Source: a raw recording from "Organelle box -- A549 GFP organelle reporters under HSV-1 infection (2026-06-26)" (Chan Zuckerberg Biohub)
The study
Live A549 human lung adenocarcinoma cells, each well carrying one GFP-tagged organelle marker, are filmed uninfected or with mCherry-tagged herpes simplex virus 1 (HSV-1) at MOI 3. With this marker there are 32 infected fields (wells B6, C6) and 9 uninfected fields (well A6).

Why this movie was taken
It is one infected field from well B6 in that collection, not selected for what it shows. Top left: GFP-tagged CLTA, marking clathrin-coated vesicles (maximum projection, which may not span the full cell depth). Top right: label-free phase reconstructed from brightfield, one plane. Bottom left: viral mCherry, which fills infected cells, one plane. Bottom right: Hoechst (DNA), one plane. Spinning-disk confocal, 0.352 µm per pixel; 7 frames at 0, 3, 6, 9, 12, 15 and 18 h after virus addition. Fluorescence has fixed contrast and gamma 0.7; bright parts can saturate. Bleaching, drift and focus are uncorrected. Cells can move, divide or detach unseen between frames; fields of one well may overlap and are not independent replicates.

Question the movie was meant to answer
None is stated for this field; in general, do the CLTA signal, cell shape, nuclei and viral mCherry change over 18 h after virus addition, and if so when and in which cells?

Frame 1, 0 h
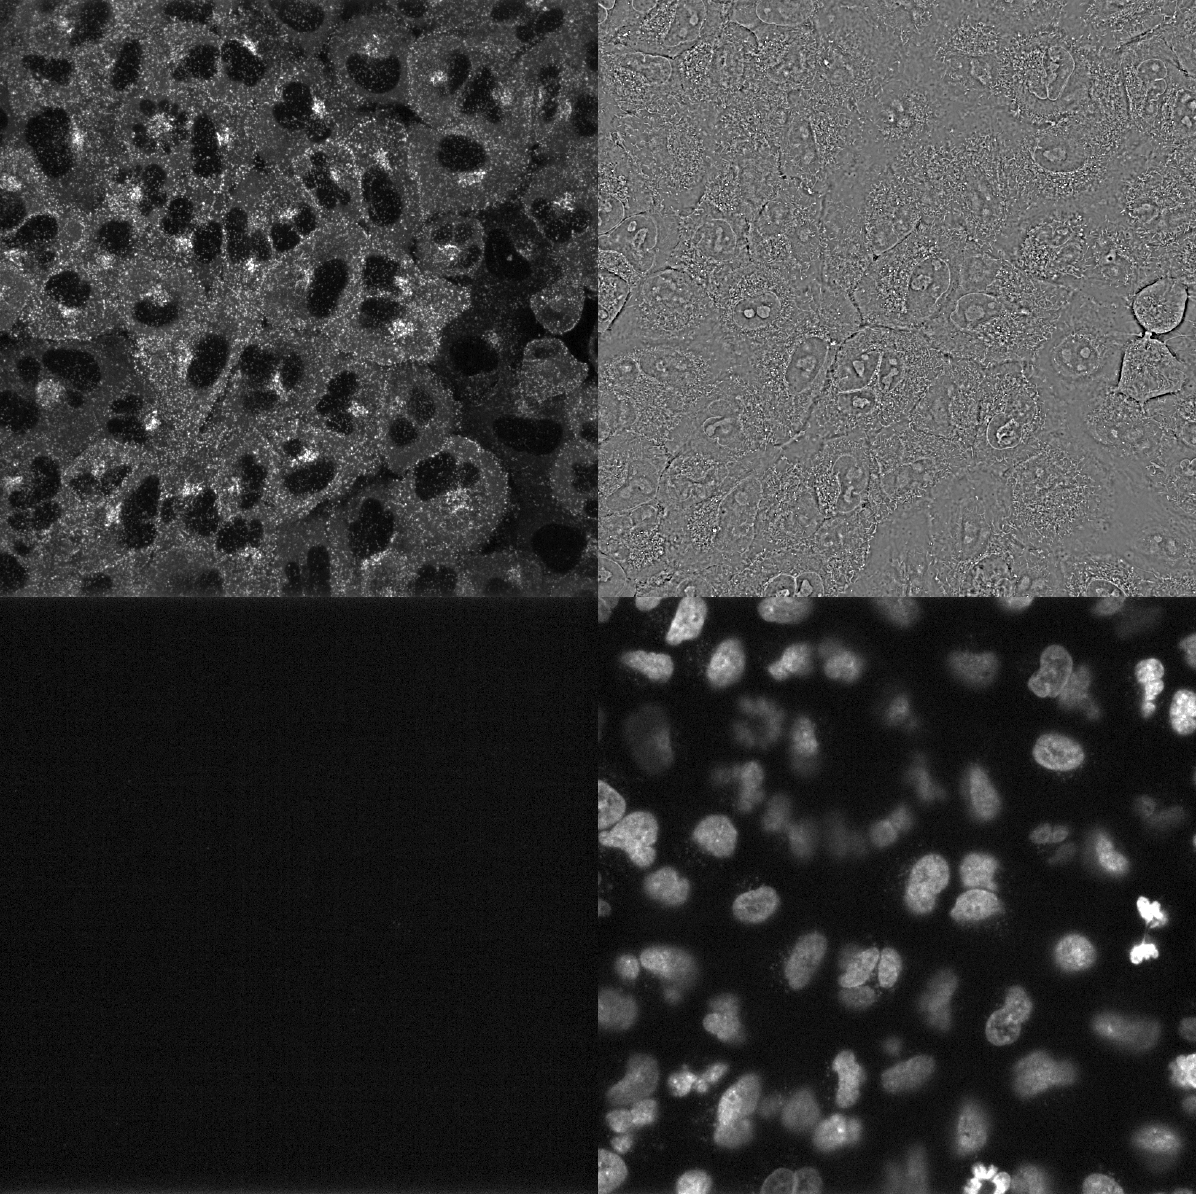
These A549 lung epithelial cells are running ordinary clathrin traffic, with no viral expression detectable yet. Clathrin light chain A joins heavy chain in coats that bud vesicles from the plasma membrane, trans-Golgi network and endosomes. GFP-CLTA fits this: scattered puncta, probably coated pits and vesicles, plus a brighter cluster beside many nuclei, probably Golgi and recycling endosomes, over a diffuse haze that is probably unassembled protein. Nuclei exclude it. Some cells at the right edge of the sheet carry much less CLTA, so expression already varies.

The experiment asks how HSV-1 reshapes this system. In other work, HSV-1 enters by fusion at the surface or after endocytosis, delivers its DNA to the nucleus, expresses genes in a cascade, and later uses Golgi and endosomal membranes to envelope new virions. Viral mCherry should report expression, and it is at background in every cell, as expected before genes switch on.

The sheet is nearly confluent and still cycling: two rounded daughters at the right hold compact, bright chromatin and touch at a narrow junction, consistent with late division. A thin DNA thread still joins the two masses, a chromatin bridge that suggests faulty chromosome segregation. A very bright rosette of chromatin at the lower edge may be another cell in prometaphase. Many interphase nuclei are already lobed or fragmented, one ring-like, so such shapes later cannot by themselves be blamed on infection.

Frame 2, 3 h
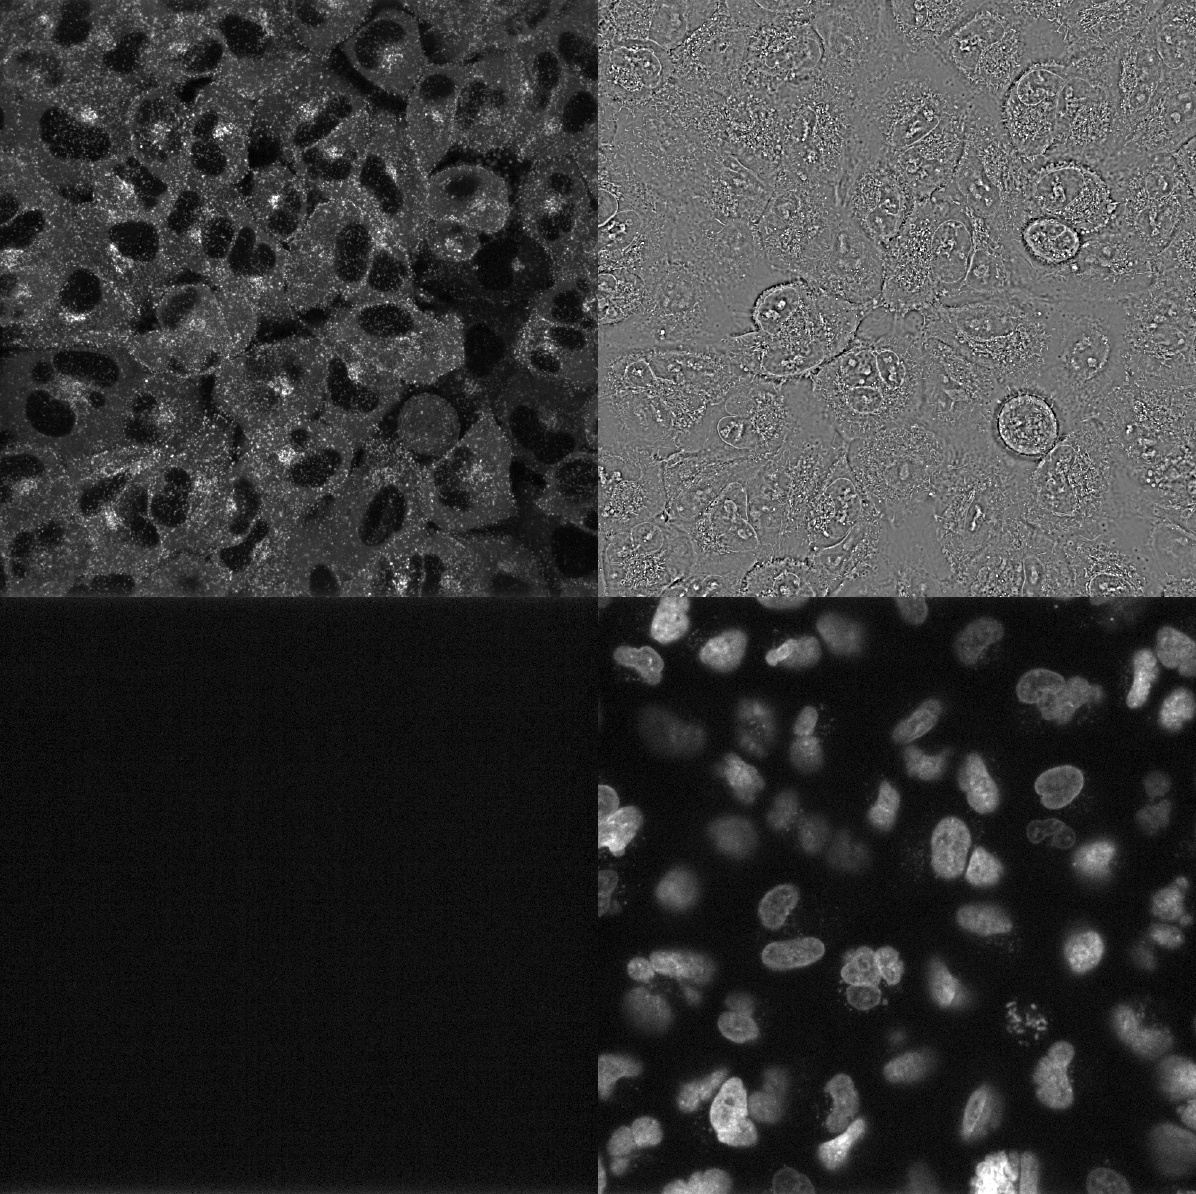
Three hours in, the cells still show no detectable viral expression: mCherry remains at background everywhere. Entry or early gene expression could be under way, since a fluorescent protein must accumulate and mature before it shows.

Clathrin traffic looks broadly preserved, with CLTA still in scattered puncta and juxtanuclear clusters. Division also continues. At the right, one rounded cell holds scattered, rod-like condensed chromatin, consistent with prometaphase. Its diffuse CLTA now fills the cell without a nuclear void, as expected once the nuclear envelope breaks down. The earlier late-dividing pair has lost its compact chromatin, and its daughters have probably flattened and rebuilt interphase nuclei. At the lower edge the rosette has become one bright, lumpy mass with CLTA gathered over it. The smoother nucleus beside it looks like an ordinary neighbour, so this cell shows no sign of having separated its chromosomes.

Narrow dark gaps have opened between some cells, and a few cells with interphase nuclei have raised, contracted margins. Uninfected sheets over the same three hours instead spread and cover bare substrate, although they start sparser. This small retraction may therefore be an early effect of infection, but it is too slight here to be sure.

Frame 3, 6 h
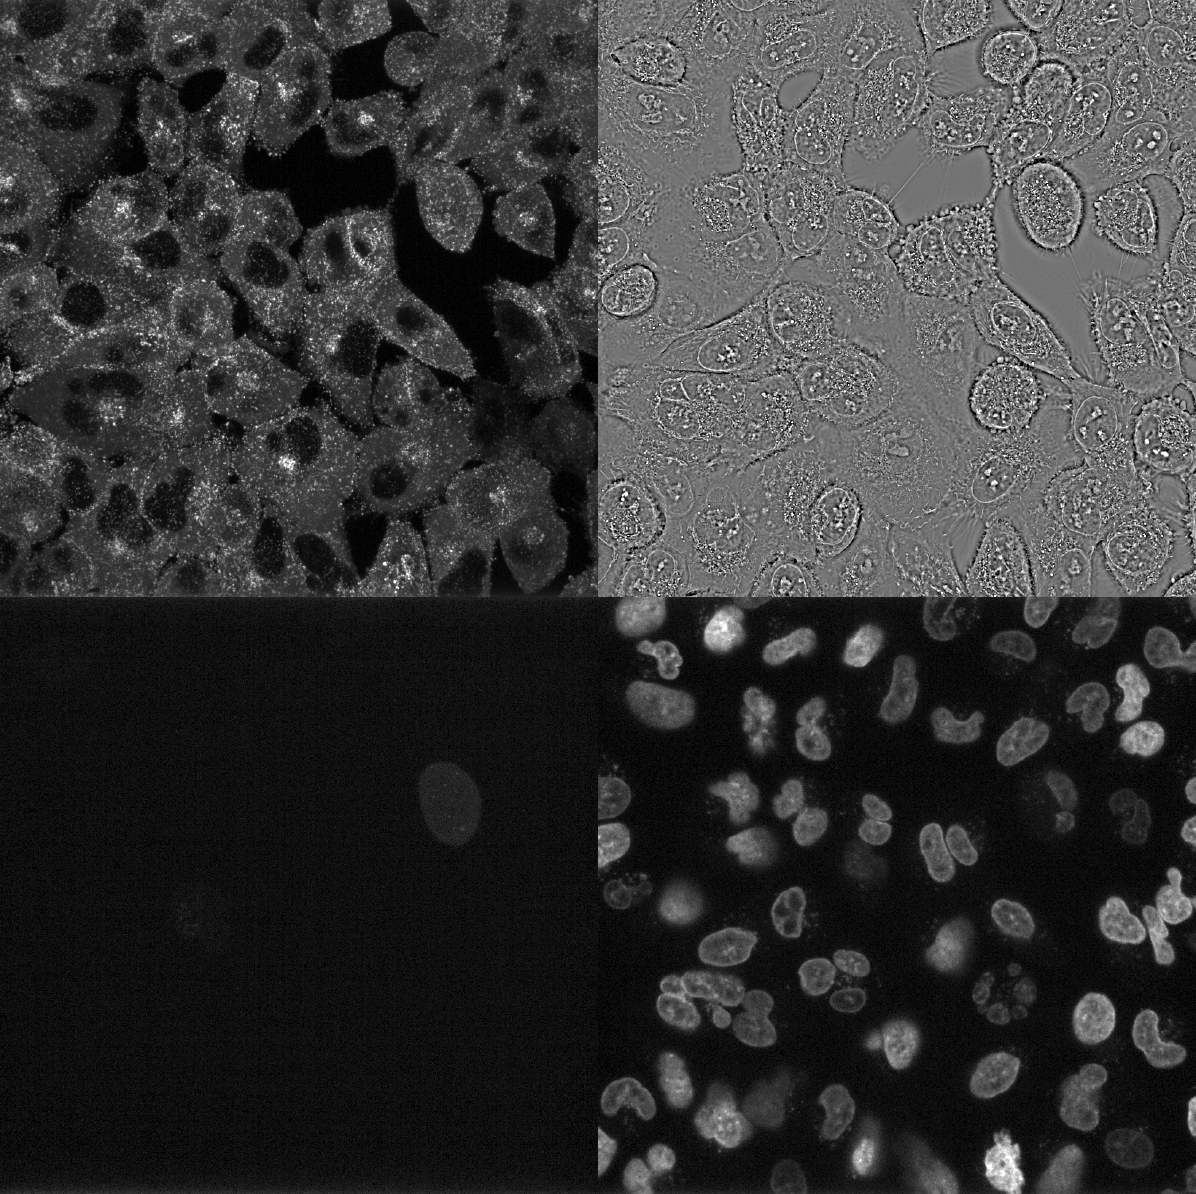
The first cells have switched on detectable viral expression. One oval, rounded cell at the edge of a gap fills with mCherry, and a second, near mid-sheet, is only barely above background, so infection is advancing unevenly. The brighter cell still has CLTA puncta, but scattered, without an obvious compact juxtanuclear cluster. Rounding alone could produce that look; most neighbours keep their usual pattern.

Gaps have widened to about 9% of the field, and fine fibres span or fringe them, consistent with retraction fibres left on the substrate as cells contract. Most bordering cells lack mCherry. Uninfected sheets are still closing their gaps at this time, so retraction probably belongs to infection and precedes a visible reporter, though signals from infected neighbours could also act.

The prometaphase cell now holds a ring of small nuclei in one rounded body. It probably left mitosis without dividing, with scattered chromosome groups each enclosed separately. A549 chromosomal instability or early infection could cause this; it shows no mCherry. At the lower edge, the bright chromatin is still one ragged mass inside a flattened cell with CLTA puncta. No cell in the field is now clearly in mitosis.

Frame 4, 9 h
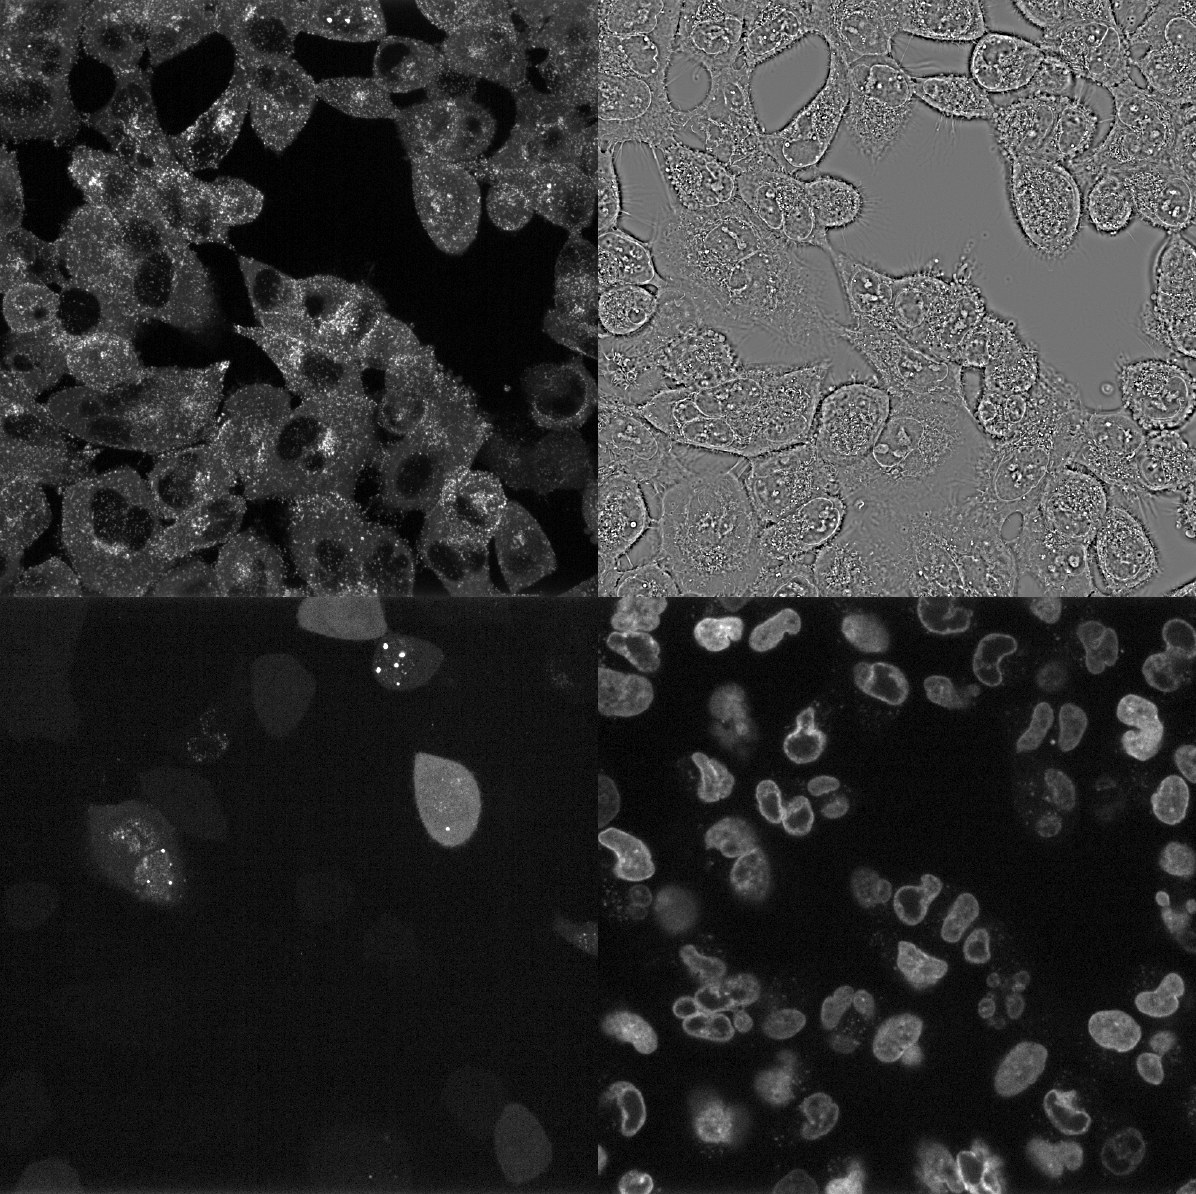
Viral expression now spreads through much of the sheet, but very unevenly. The first positive cell is about six times brighter than at 6 h, several others are newly bright, and many are only faintly above background. In other work, onset of HSV-1 gene expression varied by more than 3 h between cells even in one inoculation (PMC5671993). In a cell with two nuclei, mCherry is concentrated as grains and bright puncta inside the nuclear outlines. In a small cell with little diffuse mCherry, fine puncta trace the rim of its nucleus. Both patterns tie the puncta to the nucleus, but whether they are viral particles, assembly sites or aggregates is unknown.

Nuclei are changing too. Several have a hollow interior and a chromatin rim, including many in mCherry-positive cells. In other work, growing HSV-1 replication compartments push host chromatin to the nuclear edge (PMC6832731), and that probably explains these. The link is imperfect: the brightest cell's nuclei are not clearly hollow, and some rimmed nuclei sit in cells with almost no mCherry.

Cells have pulled together, merging gaps into one large bare area fringed by fibres, while uninfected sheets are nearly closed by now. CLTA puncta and juxtanuclear clusters persist in many cells, so clathrin organisation has not collapsed. The multi-micronucleated cell appears to survive.

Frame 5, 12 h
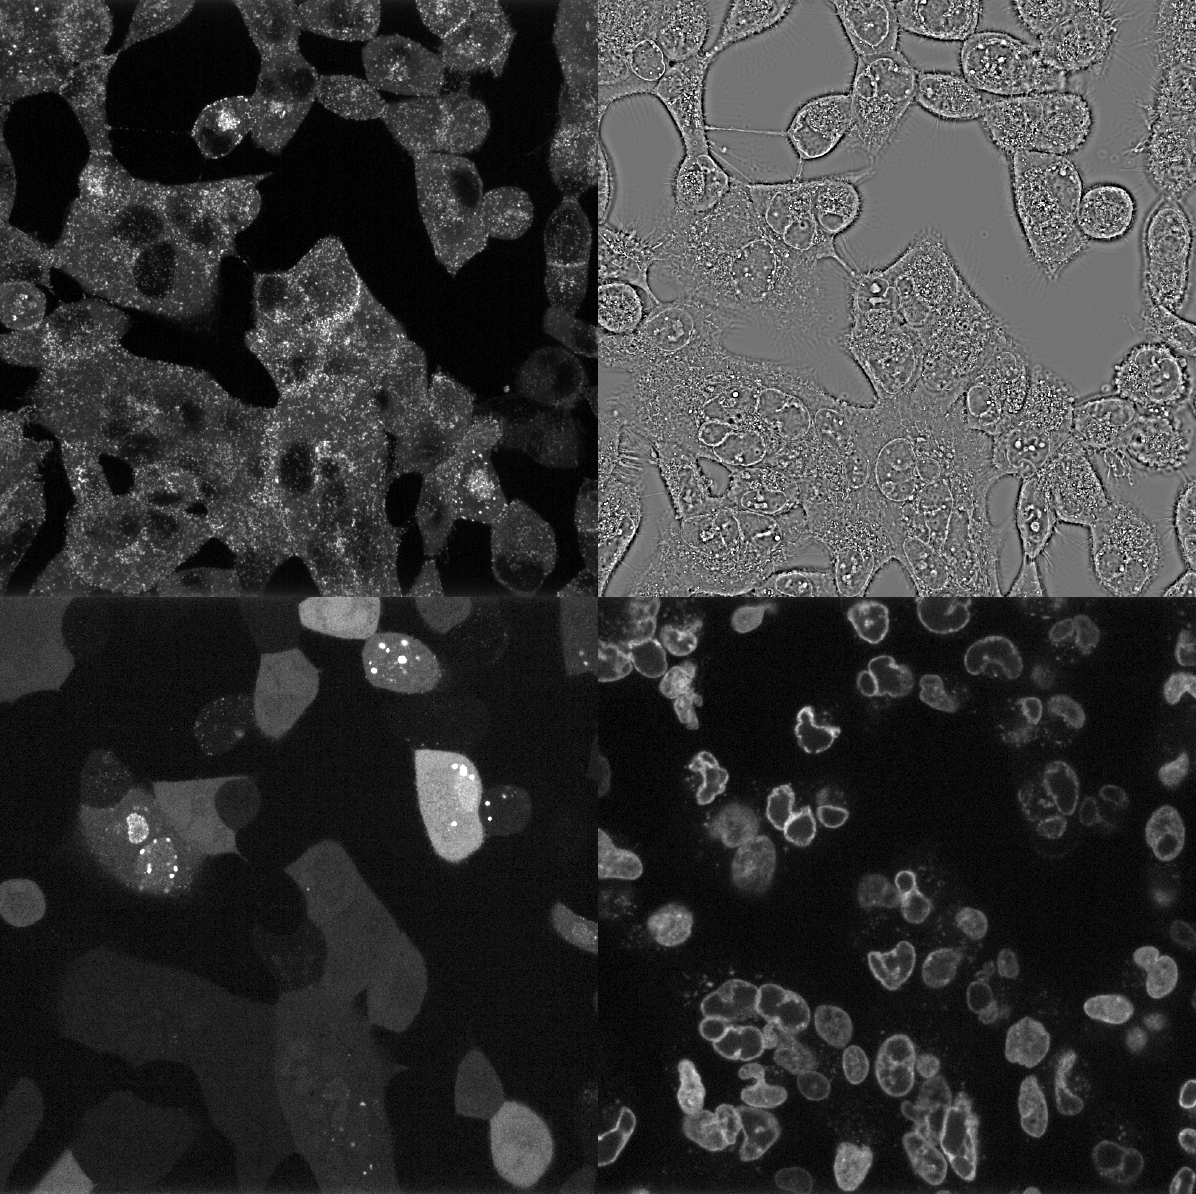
Infection now dominates this field, with mCherry over about two thirds of the cell area, and neighbouring infected cells may be fusing. Much of the lower sheet has become two broad, faint mCherry territories with clustered nuclei, meeting at a sharp step where one is about 1.8 times brighter. Cell outlines seen at 9 h in the dimmer territory have vanished and its mCherry is even, as shared cytoplasm would give. Part of its nuclear cluster is older, though: one cell there already held several nuclear lobes at 6 h. In other work, HSV-1 glycoproteins can drive such syncytia, but tightly packed, similarly infected cells could look alike. Some adjoining cells stay dark with sharp edges, so any mixing is local.

More nuclei show chromatin rims around dark interiors, now clearly more often in mCherry-positive cells, strengthening the link to viral replication compartments. The first bright cell's nucleus now has a rim too, so its exception at 9 h may have been timing. mCherry is enriched over that nucleus. In the two-nucleus cell it forms a compact body inside one nucleus and bright foci along the margin of the other, which suggests nuclear accumulation or assembly.

Bare areas keep growing. CLTA puncta persist, but the broad territories show more dispersed puncta and fewer compact juxtanuclear clusters, probably reflecting Golgi-endosome dispersal or flattening; a few rounded cells retain bright clusters.

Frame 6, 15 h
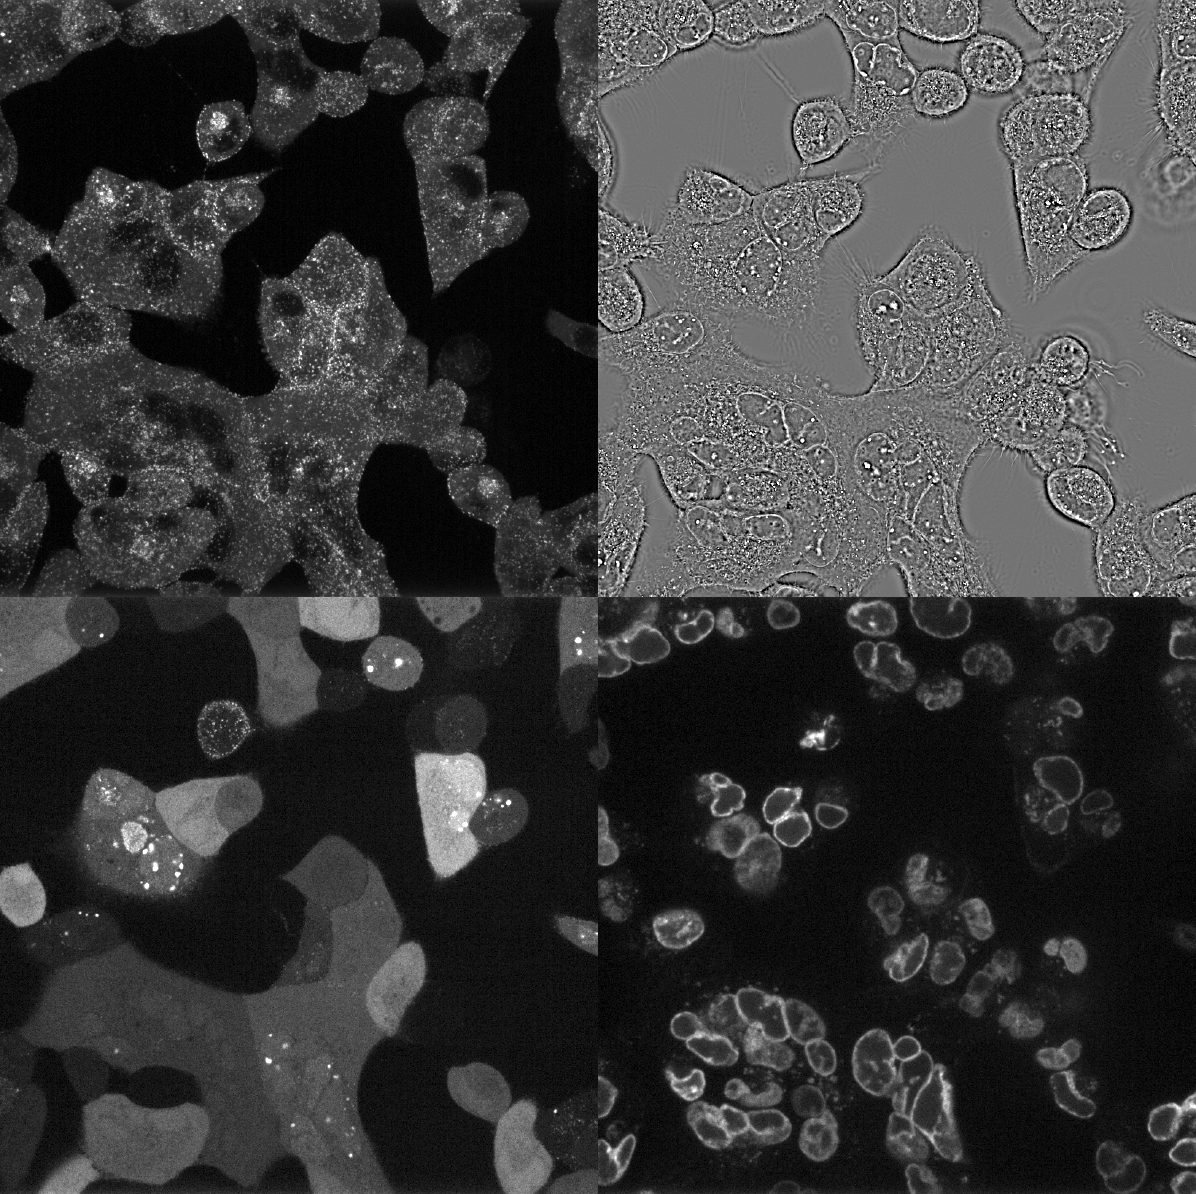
Infection deepens and its late effects become clearer: most positive cells gain mCherry, and several previously dark or faint cells now glow. Fusion, if it occurs, is local. The two broad territories, each with many clustered nuclei, still meet at a sharp mCherry step, and an oval cell that matched its neighbours at 12 h is now about 1.7 times brighter than they are. Within the brighter territory, however, a small difference between its upper and lower parts at 12 h has evened out, as mixing would do. Separate syncytia remain possible, but not one shared cytoplasm.

Chromatin rims are now smoother and widespread, including in the first bright cell, consistent with enlarging replication compartments; similar smoothing follows their growth in other work (PMC6832731). Bright mCherry puncta in the brighter territory lie mostly over nuclei. One small rounded cell differs: its rimmed nucleus has collapsed into compact, irregular chromatin, suggesting cell death, while its CLTA cluster persists. Its mCherry puncta, which traced the nuclear rim at 9 h, now stud the whole cell and its margin, while its diffuse mCherry has risen but stays weak, so this cell is probably infected itself.

Cells along the right side have been lost from view and others have rounded, with fibres trailing, so adhesion is probably failing, though some may have moved. CLTA puncta persist in the remaining cells, so clathrin assembly probably outlasts the loss of cell shape.

